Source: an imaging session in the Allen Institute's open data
# A tenth of a millimetre down, layer 2/3 prefers slower, finer patterns

Layer 2/3 of the primary visual cortex is usually treated as one processing stage. In this mouse its cells differed markedly with depth. Excitatory cells near its top favoured coarse patterns, often moving fast, and reacted promptly to sudden changes in the whole scene. Cells about 100 µm beneath them favoured slow motion, more often preferred fine detail, and as a population answered such changes about a tenth of a second later. The two groups looked at the same part of the screen and were recorded at the same moments.

Part of the split may come from what the cells are kept from answering. A small patch of stripes drove the upper cells strongly, yet while the mouse was still, the same stripes spread across the screen left their average activity almost unchanged.

## The circuit and the experiment

In the textbook scheme, the thalamus drives layer 4, which drives the pyramidal cells of layer 2/3, which pass the result to other cortical areas. Other work shows that this wiring changes gradually with depth. Cells near the bottom of layer 2/3 receive more input from layer 4, while those near the top depend more on their neighbours within the layer (Weiler et al., 2022).

The mouse was a 16-week-old female whose Cux2 cells, the excitatory neurons of the upper layers, carried the calcium indicator GCaMP6f. She was head-fixed on a running disc and had no task. In this Allen Institute OpenScope session, four sites in primary visual cortex were each imaged at two depths, about 9.5 times a second for 68 minutes. They yielded 602 "upper" cells at 130–150 µm and 336 "lower" cells at 228–250 µm.

For ten minutes, small patches of drifting stripes (gratings), shown back to back, mapped where the cells looked. Then came 100 different full-screen gratings, each shown 15 times for one second, with 1.25 seconds of grey between them. They combined four orientations (each drifting one way), five stripe widths (0.02 to 0.32 cycles per degree, coarse to fine) and five drift rates (1 to 15 Hz). The mouse ran during 21% of them, mostly in three episodes.

Each site responded to its own region of the screen, and 35% of cells had a mappable receptive field. Some 95% of cells distinguished among the gratings better than chance. Preferences below refer to the 448 cells with strong, repeatable tuning, while population averages include all cells. In the figures, "SD units" express each cell's activity relative to its own standard deviation.

## Upper cells favour coarse and fast, lower cells slow and finer

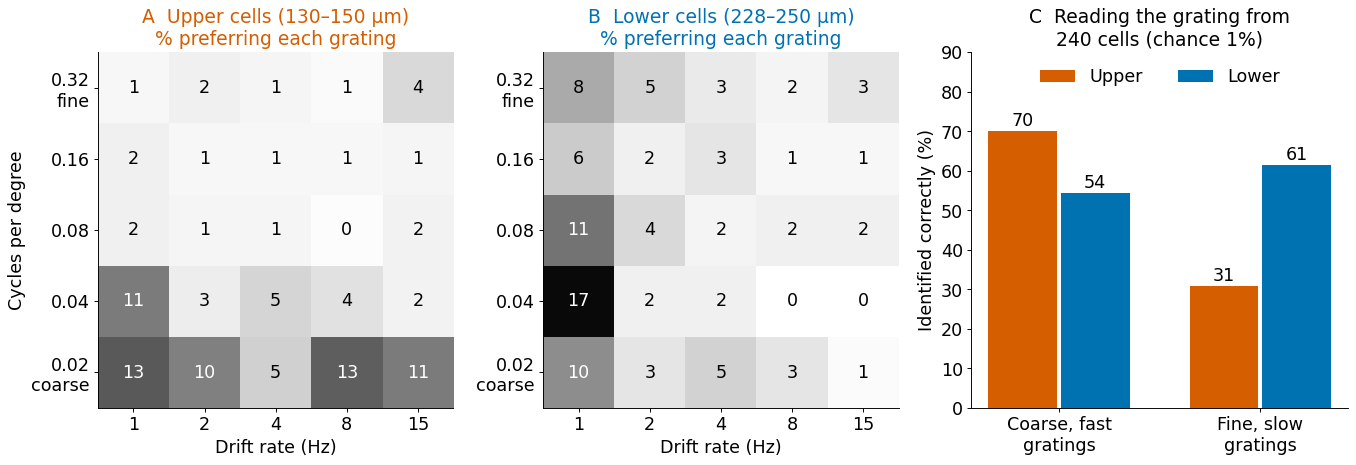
Of the well-tuned upper cells, 52% preferred the coarsest stripes, against 22% of lower cells (panels A and B). Lower cells were spread almost evenly across stripe widths but crowded at the slowest drift, with 52% preferring 1 Hz against 29% of upper cells. The sharpest difference was for gratings both coarse and fast, meaning 0.02–0.04 cycles per degree at 8–15 Hz. These were the favourite of 29% of upper cells and only 4% of lower cells.

That difference appeared at all four sites, although one lower field held only six well-tuned cells. The split held in both halves of the session and when the mouse was still. It also held among the strongest responders, and after discounting the neuropil, the mesh of axons and dendrites whose glow surrounds each cell. The depths do overlap: about a quarter of the cells at each preferred the two coarsest gratings at the slowest drift.

The preferences change what a downstream area could learn (panel C). From a single presentation, 240 upper cells identified a coarse, fast grating among the 100 alternatives 70% of the time, and 240 lower cells did so 54% of the time. For fine, slow gratings the order reversed, to 31% and 61%. Since each depth wins somewhere, image quality is an unlikely explanation.

Upper cells were also somewhat more particular about orientation. Turning the best grating by 90° left a median 3% of their response, against 13% in lower cells, or 4% and 9% after discounting the neuropil. One study likewise found orientation selectivity falling with depth (O'Herron et al., 2020), though another did not (Weiler et al., 2022). Lower cells may inherit their range of detail from layer 4. The upper cells' bias could reflect different inputs, or the suppression described next.

## A small patch does what a full screen cannot

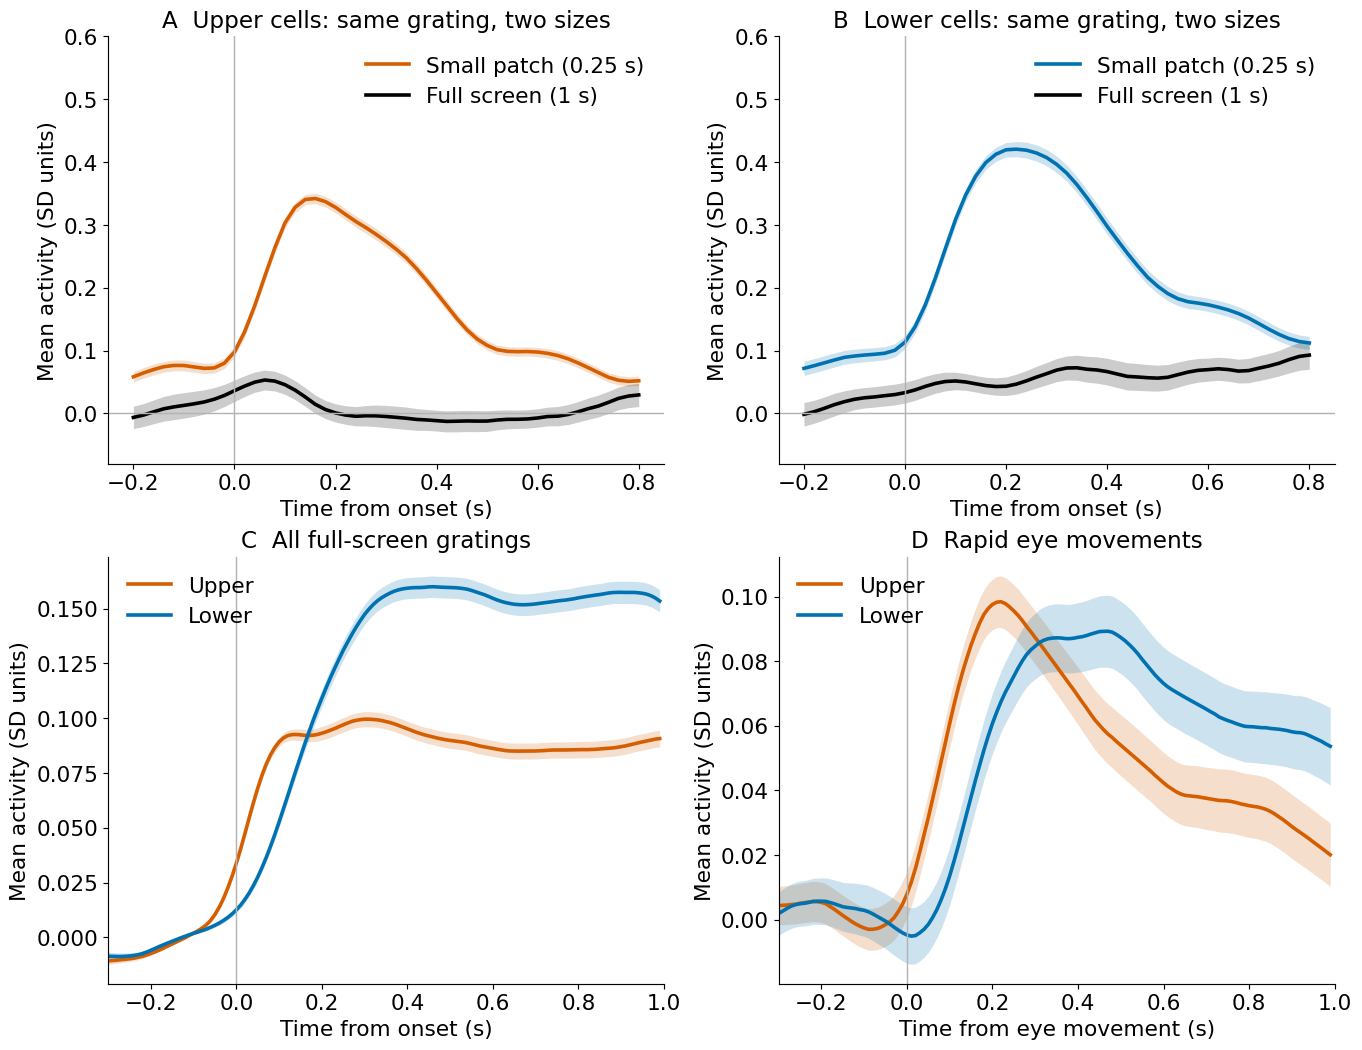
One grating, 0.08 cycles per degree at 4 Hz, appeared both as a patch and across the screen, at the same contrast. A patch in the right place drove both depths hard (panels A and B). From 0.12 to 0.34 seconds, after a small opening burst, the full-screen version produced just 1% of the patch response in upper cells (95% interval −9 to 11%) and 13% in lower cells (6 to 20%). Including the neighbouring drift rates gave 9% and 20%. Among cells with a mapped receptive field, 95% of upper and 84% of lower cells responded more to the patch.

The mouse was not running in the 30 full-screen trials compared and rarely ran during the patches, and her pupil was about the same size in both. The gap was already there in the first quarter hour of full-screen gratings, so slow fading of the signal does not explain it. Suppression was stronger in upper cells at three sites, where lower cells kept roughly a quarter to a half of their patch response. At the fourth, the full screen pushed both depths below their grey-screen level, and the lower cells fell further.

This is probably surround suppression, although the two sizes came in separate blocks with different timing. It may be an extreme case, since this grating was among the least effective on the full screen. Somatostatin interneurons are known to contribute to such suppression, by pooling horizontal excitation from across layer 2/3 and inhibiting the pyramidal cells (Adesnik et al., 2012). It is also known to be stronger in stationary mice (Ayaz et al., 2013). Here, during running, similar full-screen gratings evoked about 60% of the resting patch response in upper cells and 70% in lower cells.

Suppression complicates the idea that upper cells simply like coarse stripes. Their mean full-screen response fell fivefold between 0.02 and 0.16 cycles per degree, while that of lower cells stayed nearly flat. Yet the 140 upper cells that preferred the coarsest full-screen grating still responded to the much finer patch, about 60% as strongly as other well-tuned upper cells. One guess is that stripes of middling width recruit the surround best, so that upper cells show only what escapes it. The alternative is that a patch, having edges, contains enough coarse structure to drive them.

## The top of the layer rises first

If activity simply climbed from layer 4, lower cells should lead. They lagged (panel C). After a full-screen grating appeared, the upper population's calcium signal reached half its peak 120 ms before the lower one, with leads of 80 to 200 ms at the four sites. In estimated firing the lead was 80 ms. The lower population rose for longer and ended larger. For stripes of middling width, the upper response was mostly an opening burst that lost about half its size within the second. Absolute delays are uncertain, and slow imaging smears the curves to before zero.

The mouse's own eye movements gave a second test (panel D). After 166 saccades, the rapid jumps of the eye, upper cells again reached half their peak first, by 80 ms (95% interval 60 to 110). Most saccades came with wheel movement, but those made at rest showed a similar lead. Saccades are not tied to changes on the monitor, so stray screen light cannot explain the lead. Nor can a clock error between depths, because fast fluctuations shared by the two lined up in the same frame.

The lead depends on the stimulus. For small patches the two depths began rising almost together and reached half peak only 20–50 ms apart. Single cells shown their preferred gratings differed by about 50 ms. The long lag therefore probably reflects how excitation and inhibition unfold after a change in the whole scene, more than conduction time. A thalamic pathway that bypasses layer 4 and ends in the most superficial cortex (Cruz-Martín et al., 2014) could supply the early drive, but that is a guess.

Saccades during the grey gaps were followed by about as much activity as those during gratings. This fits the non-visual saccade signal that the pulvinar, a higher thalamic nucleus, sends to this area (Miura and Scanziani, 2022), although the screen's edges also shift on the retina. The population gave no measurable warning of action. Its mean activity was flat from 0.4 to 0.1 seconds before saccades. It also showed no reliable rise ahead of 141 wheel movements from rest, most of them fidgets, and rose once they began.

## Narrowly tuned cells make a code that needs hundreds

A typical well-tuned cell gave more than half its best response to only 3 of the 100 gratings. A small random group therefore has little to say about most stimuli. On held-out single presentations, 10 random cells identified the exact grating 6% of the time, 50 cells 26%, 200 cells 52% and all 938 cells 76%, where chance is 1%. The 50 most informative cells, chosen on separate trials, reached 57%.

The errors were nearly all of one kind. The full population got orientation right 99% of the time, and stripe width 99%, but drift rate only 77%. These cells seem to separate the layout of a pattern more sharply than its tempo. That would follow if selective wiring sets the spatial preference while broader temporal filters set the rate preference. Slow calcium signals also discard spike timing, which may carry the missing information.

## Running doubles the response, except to the fastest and finest gratings

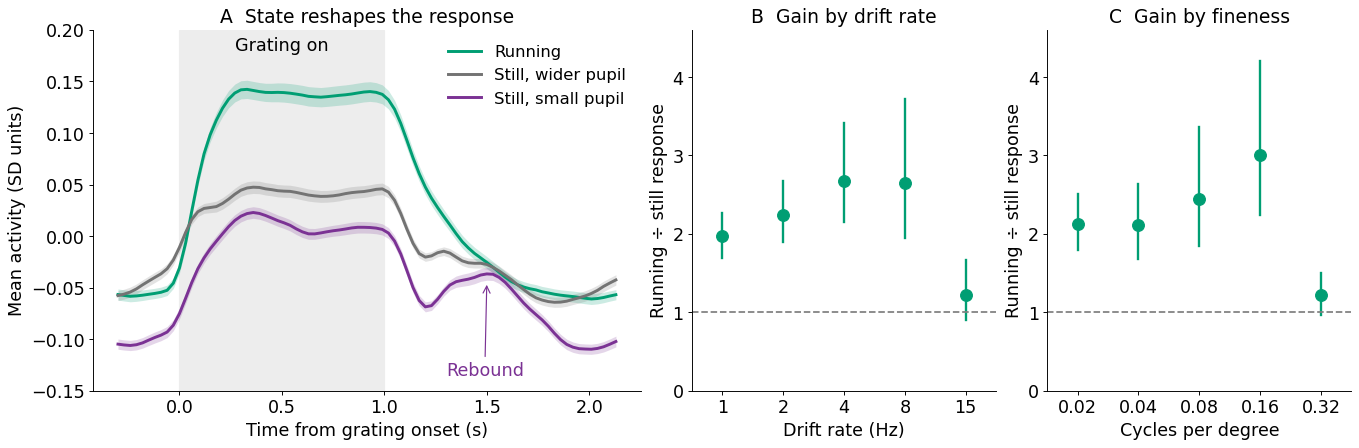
Running doubled the mean response to gratings, at both depths and in each of the three running episodes (panel A). Well-tuned cells responded 1.5 times as strongly to their best gratings, although one in ten lost more than half its response.

The gain was uneven (panels B and C). It was 2.0 to 2.7 for drift rates from 1 to 8 Hz, but only 1.2 at 15 Hz (95% interval 0.9 to 1.7). It was 2.1 to 3.0 for four stripe widths, highest where the resting response was smallest, but 1.2 for the finest. Cells preferring 1–2 Hz gained 1.8-fold, and those preferring 8–15 Hz only 1.2-fold. Cells preferring the finest stripes, however, gained an ordinary 1.5-fold, so the drop for fine stripes belongs to the population average and not to those specialists.

The shortfall at 15 Hz is unexpected, because in the thalamus running favours responses to fast drift (Aydın et al., 2018). One possibility is that running works here largely by easing suppression. Gratings near the limits of vision may recruit little suppression and leave little to release. The pupil was also 1.6 times wider during running and the eyes moved more, so locomotion, arousal and changed optics cannot be separated.

Doubling the response did not clearly improve the code. With equal, small numbers of trials in each state, gratings were identified 51% of the time during running and 46% at rest, a gap similar to that between one draw of trials and another. A readout built only from rest trials fell from 73% to 52% when applied to running. It still recognised orientation and stripe width, but tended to judge the drift too slow. The state itself was easy to read, even from the grey gaps: 200 cells ranked a running moment above a still one 92% of the time, in an episode the readout had not seen.

## At low arousal, the cortex rebounds after the grating

Stillness was not a single state. In the third of still trials with the smallest pupil, activity fell when the grating ended, reached a trough 0.2 seconds later, and then rose again on the grey screen (panel A, purple). This rebound peaked about half a second after the grating vanished. Its height above the neighbouring troughs was 37% of the response to the grating itself. It shrank to about 10% in the third with the widest pupil, where a small, earlier bump remained, and disappeared only during running.

The rebound was a weak, widely shared event. It was individually detectable in 16% of cells and was also present in the neuropil. It occurred at all four sites, at one only as a shoulder, and its size varied together across them from trial to trial, with correlations of 0.43 to 0.69. Excluding trials with saccades left it unchanged. Pupil size predicted it only loosely on single trials (rank correlation −0.16), though better than chance.

The rebound could be a response to the disappearance of stripes, weakened by arousal. Another candidate is the loop between thalamus and cortex. When the pupil is small, thalamic relay cells are known to hyperpolarise and fire in bursts, while visual cortex oscillates at 3–6 Hz (Molnár et al., 2021). Withdrawing a stimulus could set off a short run of that rhythm, which imaging at this speed would blur into one bump.

## A grey screen has its own cells

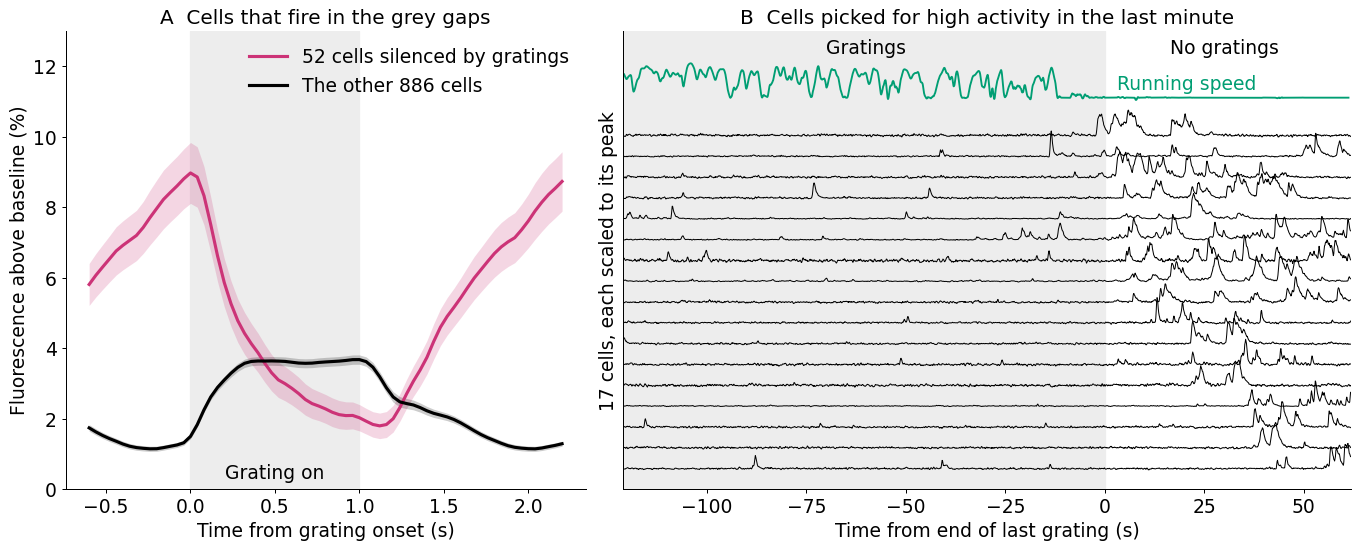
Fifty-two cells, 5.5% of the total, worked in reverse (panel A). They fired in the grey gaps, and gratings cut their estimated firing to a median 14% of that level. These few cells supplied 24% of all the activity late in the gaps. They made up 6.8% of upper and 3.3% of lower cells, though the counts are small. The silencing belonged to the cells themselves: uncorrected fluorescence fell in 51 of the 52, while the surrounding neuropil usually brightened.

Their fluorescence climbed through each gap and peaked just as the next grating arrived, which looks like anticipation. But calcium accumulates, and their estimated firing levelled off about 0.7 seconds into the gap. Release from inhibition is the simpler reading, because as a group they were about as active during a ten-second grey pause before any full-screen grating had been shown. Other work finds that Cux2 cells as a population respond more to faint than to strong gratings, whereas somatostatin interneurons prefer strong ones (Millman et al., 2020). The silenced cells may be the extreme of that arrangement, free to fire only when large patterns are absent.

## Without gratings, activity stays high and a few quiet cells switch on

In the minute after the last grating, with the mouse still and the screen presumably grey, total estimated firing remained at 74% of its level during gratings. Seventeen cells, nine of them in one field, averaged more than one standard deviation above their usual level (panel B). They supplied 19% of all activity, against about 11% for the 17 most elevated cells of an ordinary still minute. The most elevated cells in one half of the last minute fired at about seven times their grating-block rate in the other half. Only one of the 17 belonged to the silenced group. They switched on separately, between 0 and 43 seconds after the gratings ended, and were essentially uncorrelated with one another.

A typical still minute contained no such cell. However, the session's first minute had 14 and running periods had up to 15, and this last minute followed a long run, with the pupil still enlarged. It may therefore reflect a change of state as much as the loss of the stimulus.

Activity without a stimulus bore a weaker imprint of visual tuning. During gratings, cells at the same site with similar preferences tended to fluctuate together: across pairs, similarity of tuning and shared fluctuation correlated at 0.28. In the grey gaps the figure was 0.11, above a chance limit of 0.03. The last minute gave 0.02, but short samples shrink this figure, and one minute's worth of gaps gave only 0.03 to 0.09. Much of what binds similarly tuned cells here may come from shared visual drive.

## What this session establishes

In one mouse, excitatory cells 100 µm apart differed in the patterns they preferred and in how quickly their responses rose, and at most sites in how completely a large stimulus suppressed them. Two depths cannot show whether this is a boundary or a gradient, and other work favours a gradient. No interneurons or thalamic cells were recorded, so every mechanism offered here is an inference. The measurements do show that a description of "layer 2/3" can depend heavily on the depth sampled, the size of the stimulus and the animal's alertness.

